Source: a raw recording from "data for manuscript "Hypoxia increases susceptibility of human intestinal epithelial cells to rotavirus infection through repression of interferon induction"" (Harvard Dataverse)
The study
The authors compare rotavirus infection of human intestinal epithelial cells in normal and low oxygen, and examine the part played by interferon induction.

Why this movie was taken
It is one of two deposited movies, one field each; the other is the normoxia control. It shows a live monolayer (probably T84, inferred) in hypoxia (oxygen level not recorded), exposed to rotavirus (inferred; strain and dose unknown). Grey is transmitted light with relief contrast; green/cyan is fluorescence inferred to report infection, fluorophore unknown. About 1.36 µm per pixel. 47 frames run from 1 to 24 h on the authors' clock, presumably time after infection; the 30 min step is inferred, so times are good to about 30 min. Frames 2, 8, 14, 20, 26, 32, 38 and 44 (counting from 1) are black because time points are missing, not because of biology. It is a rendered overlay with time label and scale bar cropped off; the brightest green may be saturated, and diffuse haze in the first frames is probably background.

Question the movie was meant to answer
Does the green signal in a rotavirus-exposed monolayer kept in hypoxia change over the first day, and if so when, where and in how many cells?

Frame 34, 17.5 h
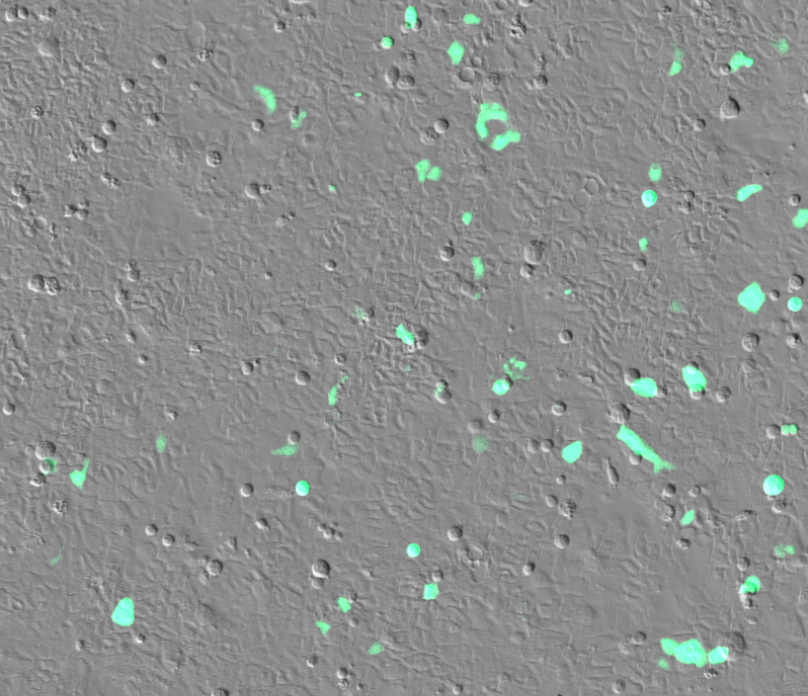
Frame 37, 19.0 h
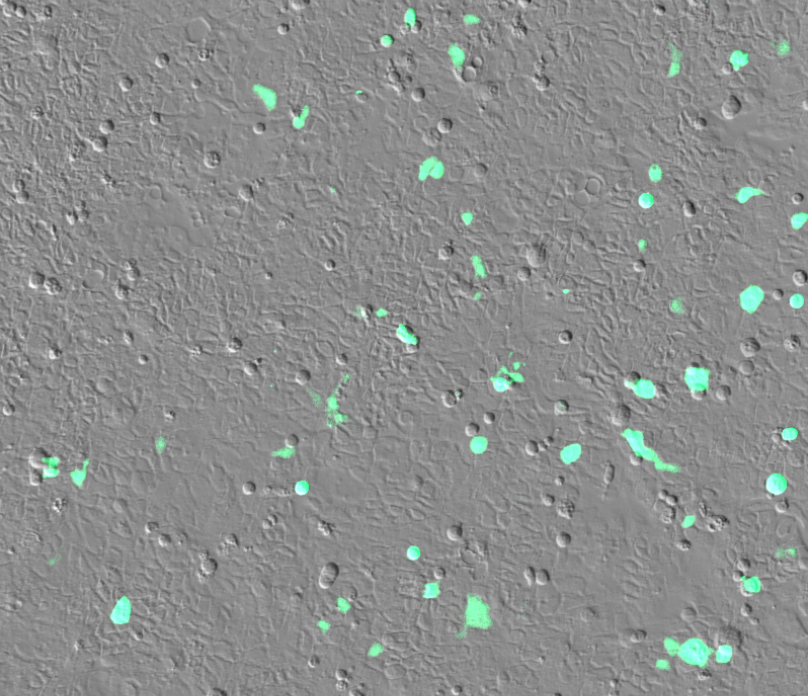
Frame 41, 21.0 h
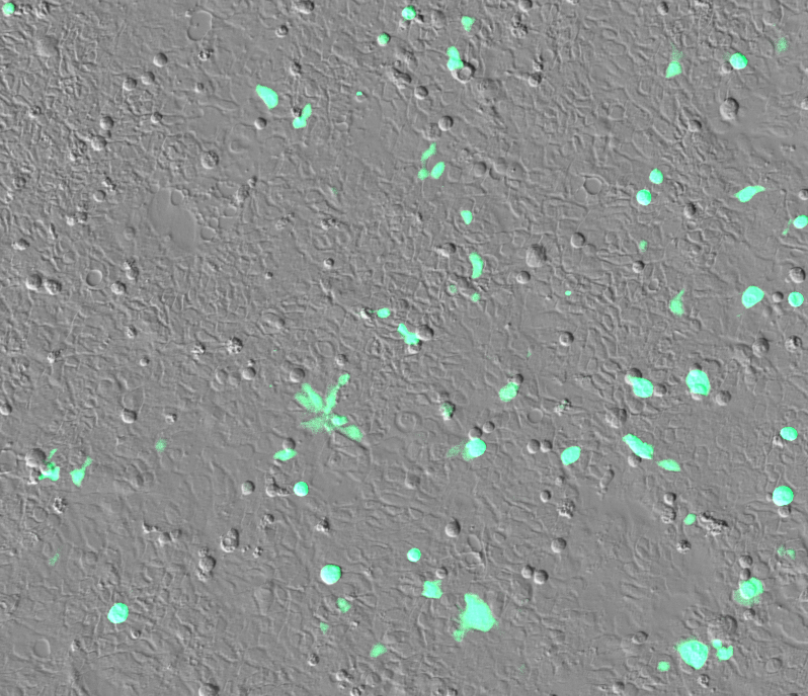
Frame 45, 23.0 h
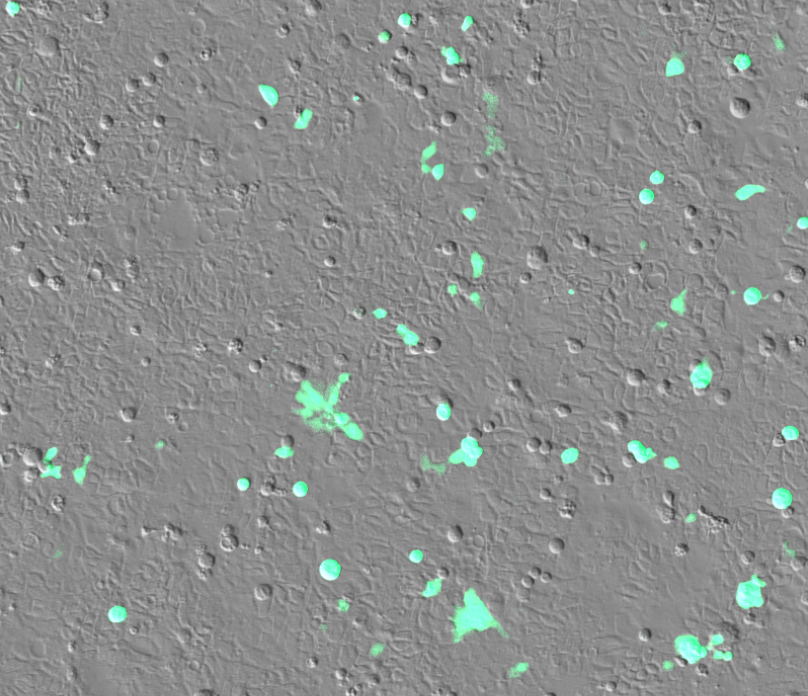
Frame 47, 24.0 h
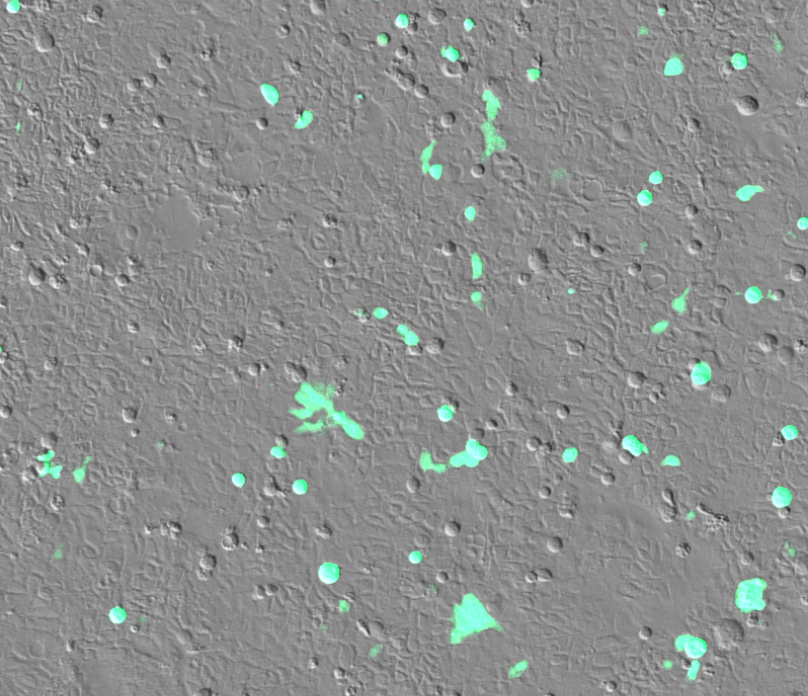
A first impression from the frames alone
A rosette of positive arms grows around the spot where an infected cell disappeared. Seen: the large round cell is gone by 17 h. By 20 h petal-like positive arms converge on its former site, brighten to 23 h, and one arm drops out by 23.5 h while the others stay. Known: epithelial neighbours close around an extruded cell as a rosette. Inference: the neighbours that seal the gap touch the dying cell and any virus it releases, so the repair step itself could pass on infection. Staggered co-infection, or one branched or fused unit, remains possible.

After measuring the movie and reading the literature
Infected petals form where an infected cell vanished
At one of seven places in two films where a long-infected cell vanished from a gut-cell layer, five petal-shaped areas around the spot lit up one to four hours later; this fits the known local spread of rotavirus from a dying cell, but chance is not excluded and nothing shows that closing the gap passed the infection on.

First, what could not be shown. Death, virus release, cell borders and the role of gap closure cannot be tested in this rendered movie, and the two spatial tests that could be run came out against a general link between cell loss and new infection nearby.

What is seen is one event. A large round reporter-positive cell lights up by 11 h, stays bright to 16 h and is gone by 17 h, leaving a small remnant. Petal-like positive arms then surround the spot. One correction matters: the north arm was rising at 11.5-12.5 h, about five hours before the loss, and it is the arm that drops out at 23.5 h. Five of six arms are new: the east arm, inside the old footprint, from 18.0 h, and the others at 19-20 h. Drift and duplicated frames are excluded. Clipping of weak green makes onsets late, and the missing frame at 19.5 h may exaggerate their synchrony, but neither could create the arms.

The event is large for its movie but not unique. New signal as great was reached at 0.65% of positions even away from it, and by 1 of 23 persistent objects over all times. Of 42 new positive components at 17-20 h, four lay near the centre, which uniform scatter matches in 21.5% of runs, though that count misses the east arm. Among seven long-positive cells that vanished in both movies, three had new signal nearby and one had a rosette; persistent objects did as well, 10 of 25.

The best explanation is still local second-round infection from a dying cell, at about even odds. Passarelli and colleagues filmed this in MA104 cells: death 5-6 h after the reporter appears and infection of adjacent cells 2-4 h after death. The intervals here, 5-6 h and 1-4 h, nearly coincide. Chance clustering of slow primary infections is the main rival. Transfer before extrusion is open, because one arm is earlier than the loss and another is slightly too quick.

That sealing the gap passes on infection has no evidence. Radial ridges surround the cell hours before it disappears and radial order does not jump at the loss. Neighbours touch a dying cell whether or not they later close over it.

The dataset record does not mention the event and the paper was not found. What is left as new is one petal-shaped example in a presumed human intestinal line. Membrane-labelled imaging, comparing arm onset with closure at many loss sites, is the deciding test.

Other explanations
1. Independent slow primary infections that happen to lie together (about 20%, raised). For: uniform scatter matches the counted components in 21.5% of runs, and new positives appear throughout. Against: five arms converging on one point, one in the old footprint; the count omits E.

2. Transfer to neighbours before or during extrusion (about 13%). For: N 5 h before the loss, E 1-2 h after, late-biased onsets. Against: no arm but N visible before the loss; no infectious release before death in MA104, another cell line.

3. One branched or fused unit, or the remnant respreading (about 10%). For: arms meet and later merge; remnant at 17 h. Against: staggered onsets, SE and NW2 first appear away from the centre, N vanishes alone. Borders are not resolved.

4. Repair-specific transmission (about 5%). For: petal geometry and an arm inside the gap. Against: ridges precede the loss; nothing separates it from adjacency.

5. Rendering or projection (about 2%): cells at different heights could seem to converge, and clipping plus the missing 19.5 h frame could exaggerate synchrony. Neither would create the bright arms.

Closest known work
Nearest: PMC11854656 (opened; Passarelli et al. 2025, Cells). Same: UnaG rotavirus, 30 min frames, primary cell dies 5-6 h after signal, adjacent cells form a colony 2-4 h after death, release exposed to extracellular trypsin. Differs: MA104 monkey kidney cells at 21% oxygen; no extrusion, rosette or gap closure in the passages read. Left as new: one petal-shaped example in a presumed human intestinal line in hypoxia.

PMC9472630 (opened): UnaG rotavirus spread in T84, limited by type III interferon, second round placed near 24 h, later than these arms. No loss followed by a rosette in the passages read.

PMC10790754 (opened): calcium waves prime neighbours for spread in MA104. No rosette in the passages read.

PMC13614396 (opened): rhinovirus-infected airway cells are extruded; they infect fresh epithelia but the monolayer does not appear reinfected. Differs in virus, tissue and outcome.

PMC10066035 (abstract only): extrusion of enterovirus A71-infected colon organoid cells.

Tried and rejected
- Loss against persistence: median new area 33.5 px (hypoxia, 10 flagged losses) and 12 px (normoxia, 13) against 16 and 37.5 px at persistent objects. Stricter version: 3 of 7 losses against 10 of 25 persistent objects reached 100 px. No enrichment. Objects in the area test may be fragments or moved cells.
- Clustering: 4 of 42 new components near the centre, P 0.215 under uniform scatter. Not significant; E missed.
- '0 of 36 persistent objects' as proof of rarity: weakened by 1 of 23 reaching 763 px over all times, and by a 1,392 px site elsewhere.
- Radial order as a sign of closure: 92nd-99.9th percentile of random sites from 7 h on, highest before any green (8.5 h) and at 24 h, no jump at the loss. Crude measure.
- My first argument, that arms come too soon after the loss to be second-round: withdrawn, since published secondary onset is 2-4 h after death.

